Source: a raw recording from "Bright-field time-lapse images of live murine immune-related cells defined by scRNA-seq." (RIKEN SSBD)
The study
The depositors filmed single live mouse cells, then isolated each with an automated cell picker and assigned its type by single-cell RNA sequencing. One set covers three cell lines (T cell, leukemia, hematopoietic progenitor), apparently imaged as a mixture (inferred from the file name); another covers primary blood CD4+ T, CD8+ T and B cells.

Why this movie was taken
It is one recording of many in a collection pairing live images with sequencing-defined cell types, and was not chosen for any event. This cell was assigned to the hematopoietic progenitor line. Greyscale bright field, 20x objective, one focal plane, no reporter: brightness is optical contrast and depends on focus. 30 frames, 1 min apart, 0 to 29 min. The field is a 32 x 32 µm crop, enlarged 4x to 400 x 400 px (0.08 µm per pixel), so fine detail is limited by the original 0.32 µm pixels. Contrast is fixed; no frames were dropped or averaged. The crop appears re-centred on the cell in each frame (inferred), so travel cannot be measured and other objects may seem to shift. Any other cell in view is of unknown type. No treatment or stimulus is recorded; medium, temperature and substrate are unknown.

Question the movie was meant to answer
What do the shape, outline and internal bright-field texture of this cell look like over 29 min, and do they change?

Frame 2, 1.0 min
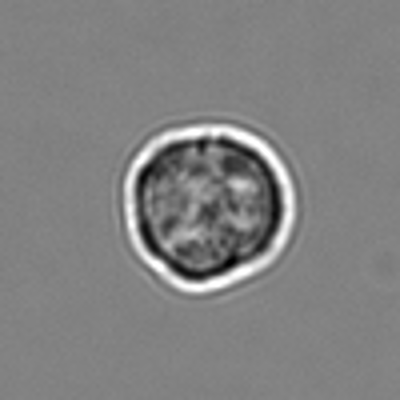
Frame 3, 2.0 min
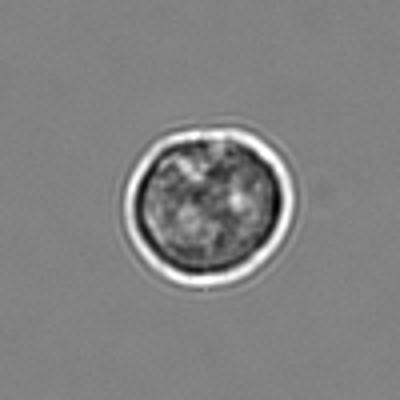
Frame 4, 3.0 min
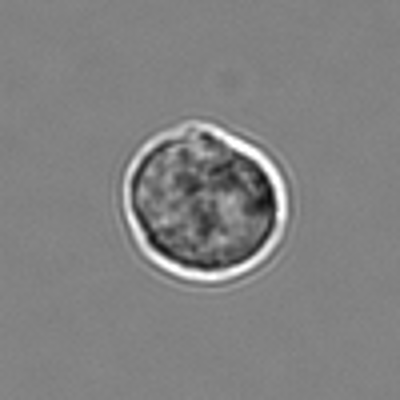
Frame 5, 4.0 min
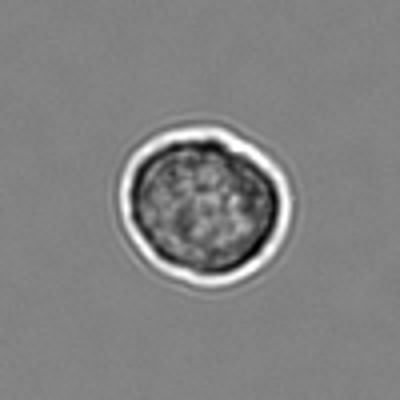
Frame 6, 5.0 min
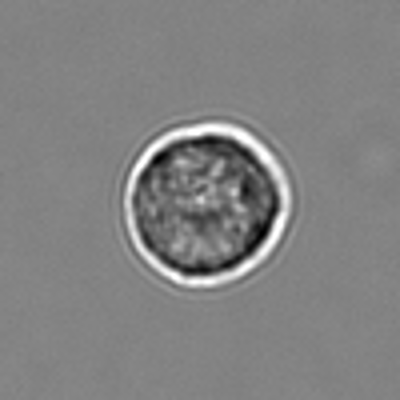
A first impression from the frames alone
Loose bodies pass the cell with nearly the same velocity early and late, suggesting steady relative drift. Seen: if one body is followed through each passage, every step points roughly the same way and covers about 8 to 12 µm per minute (my estimates by eye). The 26-29 min body advances by similar steps along an almost straight line. This differs from the earlier note, which described the body as passing round the cell. The notes treated the bodies only as debris and did not compare their motion. Inference: shared direction and speed more than 20 min apart suggest that either the medium flows steadily past the cell, or the cell moves steadily past resting objects. The re-centred crop hides which. About 10 µm/min is within the range known for amoeboid leukocytes, but convection, settling flow or stage drift is likelier for a round, unpolarised cell. The bodies therefore give some information about relative motion that the background treats as lost.

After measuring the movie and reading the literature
Drifting specks stay still; the cell probably moves
Specks that seem to stream past this round blood-progenitor cell hold still in the camera view, while the cell shifts about 235 micrometres in 29 minutes along a nearly straight path, probably because it is being carried along, although this movie alone cannot exclude a drifting stage.

What cannot be tested comes first. The full field, neighbouring cells, stage log and flow are all missing, so why this one cell changes position is inference.

The first reader noticed that faint bodies pass a round progenitor cell at similar velocity early and late. That holds: 5 of 5 measured steps point the same way, at about 8 to 12 um per minute, though the late single steps are imprecise because the cell's halo overlaps the body.

The centred crop was thought to hide what is moving. It does not hide it completely. The nearly blank background carries a weak texture, and after masking cell and bodies its shift could be read in 29 of 29 steps, with two-minute shifts matching the sums. One patch of it recurs in a movie from a different plate, well above mirrored controls, so it belongs to the camera or optics. Relative to it, the bodies are at rest in 3 of 3 passages, and the cell shifts 235 um along a 239 um path at 8.3 um per minute on average, slowing to 2-3 near 14-16 min. The apparent streaming is thus produced by the cropping. The drift is persistent, not steady.

Two readings survive. Either the cell travels through a still field, or the stage drifts under a stuck cell and the bodies are dust on the optics. In this movie the bodies fit the camera texture within measurement error, so they cannot decide. Another movie helps: the plate8_11 speck deviates slightly from the texture, by more than its localisation error, as a sample object would, and stays put while that cell moves 11-13 um per step. On the same plate as one travelling cell, another stays in place. I put true cell travel at about 82%.

If it travels, being carried is likelier than crawling. The outline is nearly circular (1.04), its long axis ignores the heading, and 4 of 4 travelling cells from three plates head into one image quadrant. Against that, 2 of 6 cells hardly travel, same-plate cells do not change speed together, and the bodies are not carried. A few steps preserve internal texture, which argues against rolling on those steps, but most do not. Speed alone is compatible with active migration.

The record reports none of this and I found no paper from it. That suspension cells float across a dish is known (PMC6706139). What remains is practical: in these crops, displacement relative to the camera can be recovered from the background.

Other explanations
1. Flow carries the bodies past a resting cell: about 3%. Bodies hold still relative to the camera in 3 of 3 passages. Flow that carries the cell but not stuck bodies is the favoured cause.
2. Stage drift with a stuck cell and dust on the optics: about 15%. For: bodies 1-3 fit the camera texture within measurement error, as dust would; on a straight path body 3 passed within about 4.3 um of the cell centre between f28 and f29 with little or no net displacement; the shared quadrant would also fit drift. Against: plate8_11's body; plate16_70 stays while plate16_63 moves; step series of same-plate pairs do not correlate (rho -0.16 and -0.24, n 29; -0.47 and -0.10, n 14), which matters only if filmed together. The local background does not match between similar-looking bodies in different movies, so they are not one dust spot; this does not exclude several.
3. Active migration: about 22%. For: speed within the quoted immune-cell range; speed and heading change smoothly; two of the 7.5-9.3 um steps keep residual texture (r 0.53, 0.64; far-pair max 0.50), against rolling there. Against: round outline; no axis along heading. The dark-material offset (0.94 um) is partly seen in the stationary cell (0.60 um in x), so it does not show a front.
4. Erratic re-centring: rejected, offsets are additive.

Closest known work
Nearest opened: PMC6706139 (passages). Suspension (Jurkat) cells float through the dish and leave the field unless held under agarose. Same: passive drift of non-adherent blood cells. Left as new: only the recovery of the travel of one centred-crop cell from its background, a technical point.
- PMC11355451 (passages): stage relocation causes jitter and drift that must be separated from cell motion; optical flow on full fields, not camera texture.
- PMC11520405 (passage): immune cells can exceed 10 um/min; other cells.
- PMC9519589 (passages): velocity and directionality of human megakaryocyte-erythroid progenitors; other species and assay.
- PMC3212573 (abstract only): amoeboid cells walk, glide and swim using pseudopods; relevant to the active rival.

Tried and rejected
Measurements against or not supporting the reading:
- I first counted body 3's looser fit (0.3-0.5 um) as evidence that it is a sample object. The paste test shows f29 is unreliable (bias 1.02, 0.44 um), so that argument is withdrawn.
- Texture acceptance threshold z 5.5: 1 of 30 control pairs in plate13_87 passed, 0 of 30 in each other movie. Unthresholded control peaks reached 6.2 (plate16_63) and 5.8 (plate13_87). plate8_11 has 3 of 28 contradicting lags.
- No shift accepted for 8 of 29 steps in plate2_33 and 15 of 29 in plate16_63.
- Pixel-scale high-pass: only some steps recovered.
- Sub-pixel test of a camera-fixed texture: inconclusive in 5 of 6 movies.
- Map matching: 1 of 5 other movies matched main; plate13_87 (5.5) was at control level (5.2).
- Interior texture similarity vs step length: no relation (rho -0.17, p 0.39); most steps keep little texture, so rolling is not excluded overall.
- Fibre in plate13_87 stays sharp in the crop, not in the texture frame; unusable as a fixed mark.
- view_frames with gain saturated; first segmentation failed, replaced in a check.
- Raw-data handling: centred cropping produces the apparent streaming. The single focal plane hides body height. 4x enlargement limits detail, and whole-pixel crops are assumed. No averaging or projection was applied.

